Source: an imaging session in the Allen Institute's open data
# Inhibitory cells in mouse visual cortex keep reporting a motionless grating

A picture that never moves might be expected to fade from the visual cortex, and inhibitory neurons, which pool input from many neighbours, might be expected to care little about its details. Neither held in this mouse. Long after a striped pattern appeared, its inhibitory cells still signalled which way the stripes ran and, apparently, where they lay. Horizontal stripes kept most of the population more active than vertical ones. A band of large cells, about 200 µm deep, singled out one of two horizontal patterns and stayed active for as long as it was shown.

Neither stripe position nor the particular orientation mattered for reward. The mouse was in the first stage of learning to report changes, and it largely gave up halfway through the hour. The steady report of the picture outlasted its interest, while much of the cells' response to a change did not.

## The circuit and the experiment

Inhibitory neurons in primary visual cortex come in several families. Parvalbumin cells deliver fast inhibition near the cell bodies of excitatory neurons. Somatostatin cells are recruited more slowly and inhibit dendrites. VIP cells mainly inhibit other inhibitory cells, and layer 1 has its own types, which receive long-range input. Most of these families are only weakly selective for orientation, and their subtypes differ widely in how they follow arousal (Bugeon et al., 2022, Nature).

Here all of them carried the calcium indicator jGCaMP8s, so any assignment to a family below is a guess. The recording followed 432 cells in one adult male, in a column 400 µm wide, at eight depths from 40 to 312 µm, about 11 times a second. Activity is given as the percentage rise of fluorescence above baseline (ΔF/F), and differences as percentage points.

The head-fixed mouse stood on a running disc facing a stationary grating, as in the published training protocol (Garrett et al., 2020, eLife). Every 7 to 67 s, typically 9 s, the grating turned by a right angle with no blank in between. A lick within a second earned water, and 18 changes came with a free drop. There were 298 changes among four gratings. Those at 90° and 270° are called horizontal A and B here, and those at 0° and 180° vertical A and B, following the usual display convention. A stationary grating turned upside down can differ only in where its light and dark stripes fall, so I read A versus B as stripe position. The images themselves were not available to confirm this.

The mouse was a slow and impulsive beginner. In the first 32 minutes it caught 66% of changes, typically licking after 0.8 s. It also licked after 7 of 16 sham changes and spoiled two thirds of its trials by licking early. After that it caught only 14 of 162 changes. Three states could therefore be compared: working (licking after the change without running, 133 changes), still (no licks and almost no disc movement, 89) and running (40).

## Horizontal stripes hold inhibitory activity high

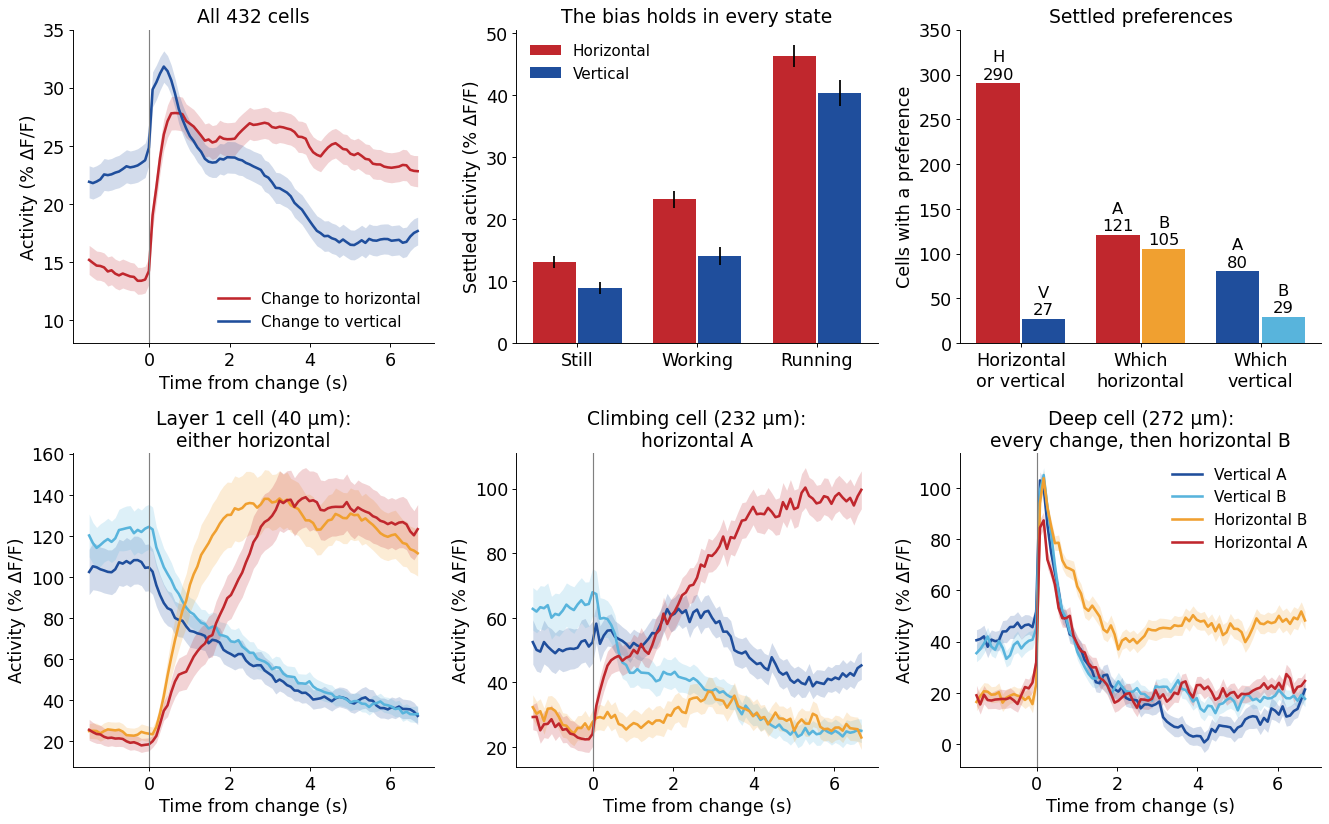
*Top: population activity and counts of selective cells. Bottom: three striking cells. Activity before time zero reflects the preceding grating, always of the other orientation. Shading and error bars are standard errors across trials.*

Every kind of change lifted the population briefly, but where it settled depended on the picture. Settled activity, meaning the level 4 to 6.7 s after a change, averaged 24% under horizontal stripes and 17% under vertical ones. With running, licking and time in the session allowed for, 290 cells preferred horizontal and only 27 preferred vertical. Horizontal cells were the majority at every depth.

Movement does not explain this. The disc moved about equally under both orientations, and the gap was present when the mouse was working (23% against 14%), running (46% against 40%) and, at half its working size, still (13% against 9%). It also lasted. Among gratings that stayed up for more than 20 s, activity at 17 to 20 s was 22% for horizontal and 9% for vertical.

The likely source is the surrounding excitatory network. Small volumes of mouse visual cortex contain unequal shares of the different orientation preferences (Kondo et al., 2016, Nature Communications), and cells that pool their neighbours would all inherit the same surplus. The mesh of inhibitory fibres between the cell bodies showed the same bias. An effect of the picture on arousal cannot be excluded, because no pupil data were available.

In the first 32 minutes, the mouse caught more changes to horizontal (45 of 59) than to vertical (32 of 58). This is only a hint of a perceptual counterpart, since its reaction times did not differ reliably.

## Half the cells distinguish two gratings of the same orientation

Pooling many inputs should average away stripe position. Yet 226 cells (52%) settled at different levels under the two horizontal gratings, and 109 (25%) did so under the two vertical ones. Shuffling the labels usually left no selective cell at all. The horizontal split was nearly even, with 121 cells for A and 105 for B, so it almost vanished from the population average. Cells of opposite preference were intermingled across the field.

The settled pattern across cells identified which of the four gratings was showing on 97% of held-out trials, against about 25% by chance, and did as well when the mouse was still. It never confused the two horizontal gratings. At 17 to 20 s after a change it still identified 35 of 37 gratings.

This detail was faint in the first response. In the first 0.2 s, the two horizontal gratings could be told apart on 69% of trials, and by half a second on 95%. The cell at lower right in the figure shows the sequence: it burst at every change, then stayed raised mainly for horizontal B.

A probable explanation is that each cell's inputs are not evenly balanced between light and dark at each point in space. An abrupt change excites inputs of all kinds and masks the imbalance. Once that volley has passed, the inputs that match the standing stripes remain, perhaps refreshed by small eye movements.

## A band of large cells climbs for one picture

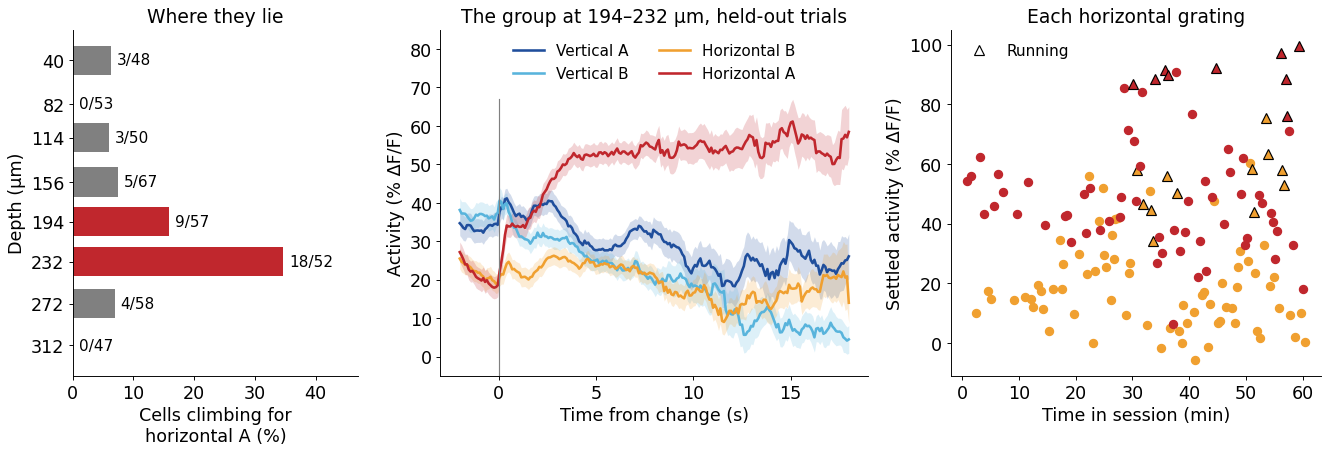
*Left: the share of climbing cells at each depth. Middle and right: the group's activity on trials that were not used to choose its members. Colours are the same in both panels.*

Forty-two cells both preferred horizontal A to B and grew brighter after their first response to it. They were concentrated in layer 2/3, at 194 and 232 µm, where they made up 27 of 109 cells (25%), against 15 of 323 (5%) elsewhere. About 20 other cells climbed for horizontal B, and only one of those lay in this band.

The band's climbers were scattered across some 300 µm of cortex. Their cell bodies were larger than those of their neighbours, with a median diameter of 16 µm against 13 µm, although large cells also give cleaner signals and are easier to pick out.

When horizontal A appeared, the group rose from 19% to 34%, paused for about a second, and climbed to 52% by 4 s. It was at 57% after 15 to 20 s. Under horizontal B it settled at 24%. The climb occurred on 59 of 66 presentations of A, including 20 of the 23 on which the mouse was still, so it needed neither licking nor reward. The surrounding fibres dimmed while these cells brightened, which argues against stray light from them as the cause.

Part of the climb is probably calcium accumulating during steady firing. Firing inferred from the fluorescence was already about twice as high for A as for B around the first second, and rose by only a fifth afterwards. The persistence and selectivity are therefore firmer results than the slope.

Somatostatin cells are one candidate, because their excitatory synapses strengthen with repeated use (Stachniak et al., 2023, Journal of Neuroscience, in touch cortex). Against that, responses that grow during a prolonged drifting grating dominated in parvalbumin and VIP cells but occurred in only a third of somatostatin cells (Heintz et al., 2022, Nature Communications). Size alone cannot settle the family. My guess is that these cells share a sustained input that arrives at this depth.

## Preferences last the hour, but running rearranges one of them

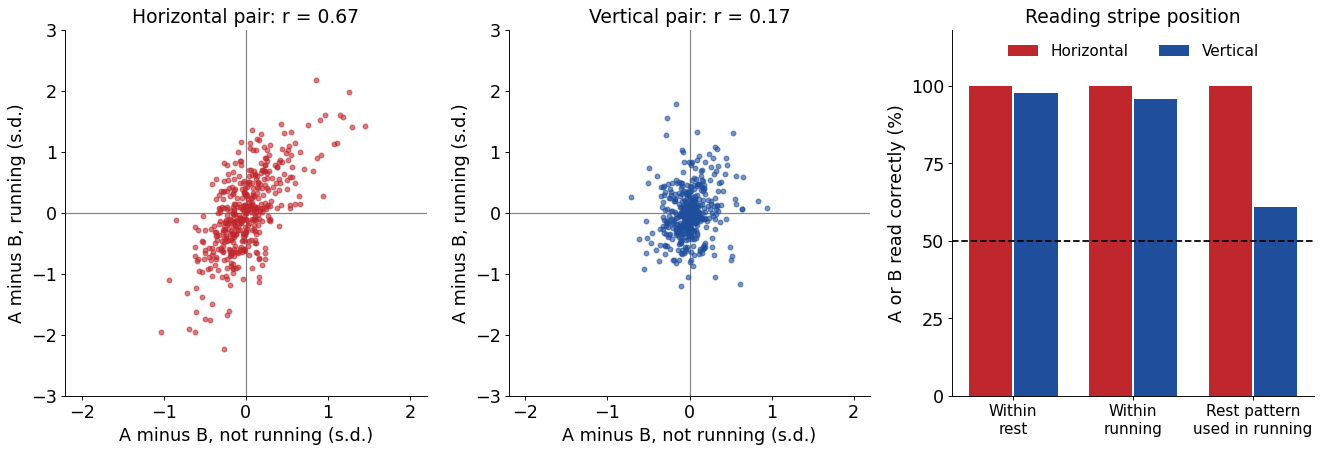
*Each dot is one cell's preference for A over B, in units of its own variability. Running here means running during the settled period (48 changes), and rest means any period without running. The dashed line marks chance.*

Orientation preference was stable. Of 282 cells with a preference in the first half of the session, 262 leaned the same way in the second, and at most one reliably reversed. Preference between the horizontal gratings was a little looser: 142 of 171 cells kept their sign and 3 reliably reversed. The focus drifted by 5 to 14 µm over the hour, most in the upper four planes, so even this turnover may not be biological. The population pattern from the first half told horizontal A from B on virtually every trial of the second.

Running raised mean activity from 11% in late-session stillness to 46%, lifting 350 cells and lowering 25. Such broad recruitment is known (Pakan et al., 2016, eLife). The surprise was its uneven effect on stripe position. For the horizontal pair, cells largely kept their preferences between rest and running, with a correlation across cells of 0.67. The resting pattern identified all 25 horizontal gratings seen while running. For the vertical pair the correlation was 0.17, and the resting pattern identified only 14 of 23, close to chance.

The information had not been lost. Judged against other running trials, 22 of those 23 vertical gratings were identified correctly. The cells still distinguished the pair, but with a different arrangement of preferences.

My guess is that the eyes are responsible. Head-fixed mice move their eyes mainly horizontally, in steps of 10 to 20° (Meyer et al., 2020, Current Biology), and the stripes in the published protocol are 12.5° wide. A sideways shift of gaze during running would move vertical stripes onto different parts of the retina and leave horizontal stripes much as they were. It would also help explain why fewer cells had a consistent preference between the vertical gratings. No gaze data were available, however, and running trials were few. With only the stillest periods as the reference, the vertical pattern carried over better (79% correct), so the rearrangement may be partial.

## A change hits deep cells hardest

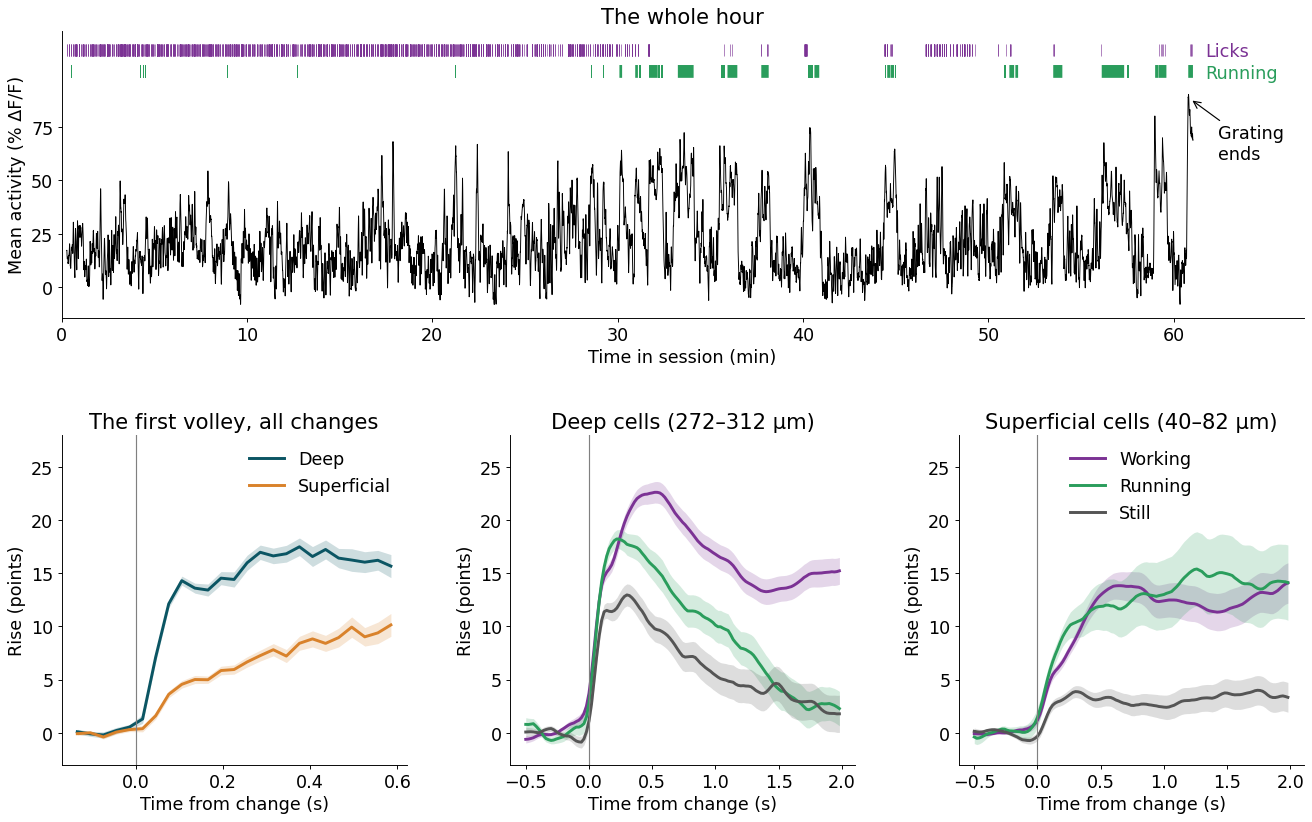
*Top: behaviour and mean activity through the session. Bottom: the start of the response in deep and superficial cells, then each group's response in the three states. Shading shows standard errors.*

A change excited 369 cells (85%) and suppressed 16. The average rise over the first 0.7 s was 9.5 points, against 1 point at sham changes.

The first volley reached all depths within about 50 ms of one another, but with unequal force. In the first 0.2 s, deep cells (272 to 312 µm) rose by 13 points and superficial cells (40 to 82 µm) by 5, with the deep cells only about 15 ms ahead. This volley was detectable for all four gratings in 69% of deep and 24% of superficial cells, a difference explained by its size.

Cells differed more in how long they went on rising. Among 272 strong responders, the time to reach half of the peak spread over about a quarter of a second, and a cell's rank in one half of the trials predicted its rank in the other (correlation 0.80). By this measure deep cells led by about 80 ms, largely because superficial cells kept climbing under horizontal stripes: the lead was 140 ms for changes to horizontal and 25 ms for changes to vertical.

Depth was only part of the order. The 194 µm plane was the fastest and its neighbour at 232 µm the slowest. Rise times also reflect each cell's calcium handling, so they are not spike latencies. The pattern fits feedforward drive from the thalamus and layer 4 that is strongest in deep cells, followed by slower recruitment through the local network.

## The later response depends on the mouse's state

When the mouse sat still and ignored the task, the deep cells' first response, within 0.17 s, kept 79% of its working size, and the superficial cells' about half. What followed shrank more. Between 0.3 and 0.8 s, deep cells rose by 21 points when the mouse was working and 10 when it was still. Superficial cells rose by 13 points and 4. Part of each gap needed no change at all: in the engaged mouse, deep cells crept up by 5 points and superficial cells by 2 after comparable pauses in licking.

The mouse supplied a control for slow fading of the recording. At minute 47 one of the free drops was followed by nearly three minutes of renewed work. The superficial response went from 4 points in the preceding still trials to 17 in these 16 trials, and back to 3 afterwards.

This later response did not signal success. In superficial cells it was 12 to 13 points for rewarded hits, for licks that came too late, and during running, when the mouse mostly ignored the change. It did depend on the picture, averaging 18 points for changes to horizontal and 8 for changes to vertical in the working mouse. Yet such activity was not purely visual. Bouts of licking with no change on the screen raised 373 cells, by 11 points across the population, and the rise began before the tongue reached the spout.

The probable mechanism is an arousal or movement-related input, perhaps cholinergic or from other cortical areas, that adds to and amplifies the visual drive, especially near the surface. This session cannot separate attention from preparation to move, and it gives no evidence that the extra activity was learned.

## A few contrary cells, and a surge at the end

Two cells, at 232 and 312 µm, dropped by 21 points at spontaneous licks while the population rose. They also dipped by 8 and 11 points at a change, but only once the glow of the surrounding fibres was subtracted, so that dip is less certain. Yet running drove both from about 30% to about 120%. They fluctuated together (correlation 0.65, or 0.45 outside running) despite lying more than 100 µm apart. They may receive a sustained running input together with inhibition from the cells that respond to brief events.

One layer 1 cell, just 40 µm deep, had the largest horizontal preference in the column: 127% under horizontal stripes and 39% under vertical. It took seconds to get there and settled at nearly the same level for A and B. Even this layer, usually associated with feedback and arousal, carried a strong signal about the picture.

The highest activity of the hour came when the grating ended. The population went from 15% to 53% before the disc moved, and peaked at 91% once the mouse ran, against 80% in a run two minutes earlier. In those last 20 s, 95 cells reached their highest level of the session. Before the task began, activity had been only 15%. High-contrast gratings suppress VIP cells (Millman et al., 2020, eLife), so release from an hour of suppression may have combined with surprise. This happened once, and what the screen showed before and after the task is not documented.

## What this column appears to do

In this one mouse, inhibitory cells carried three overlapping signals: a fast announcement that something had changed, a slower boost that depended on the animal's state, and a standing description of the picture. The third is the unexpected one. If calcium in these cell bodies tracks their output, an unchanging scene is accompanied by a specific, lasting pattern of inhibition. That pattern could hold down the excitatory cells driven by what is already there and so help a change stand out. Excitatory cells were not recorded, so this function remains a guess.

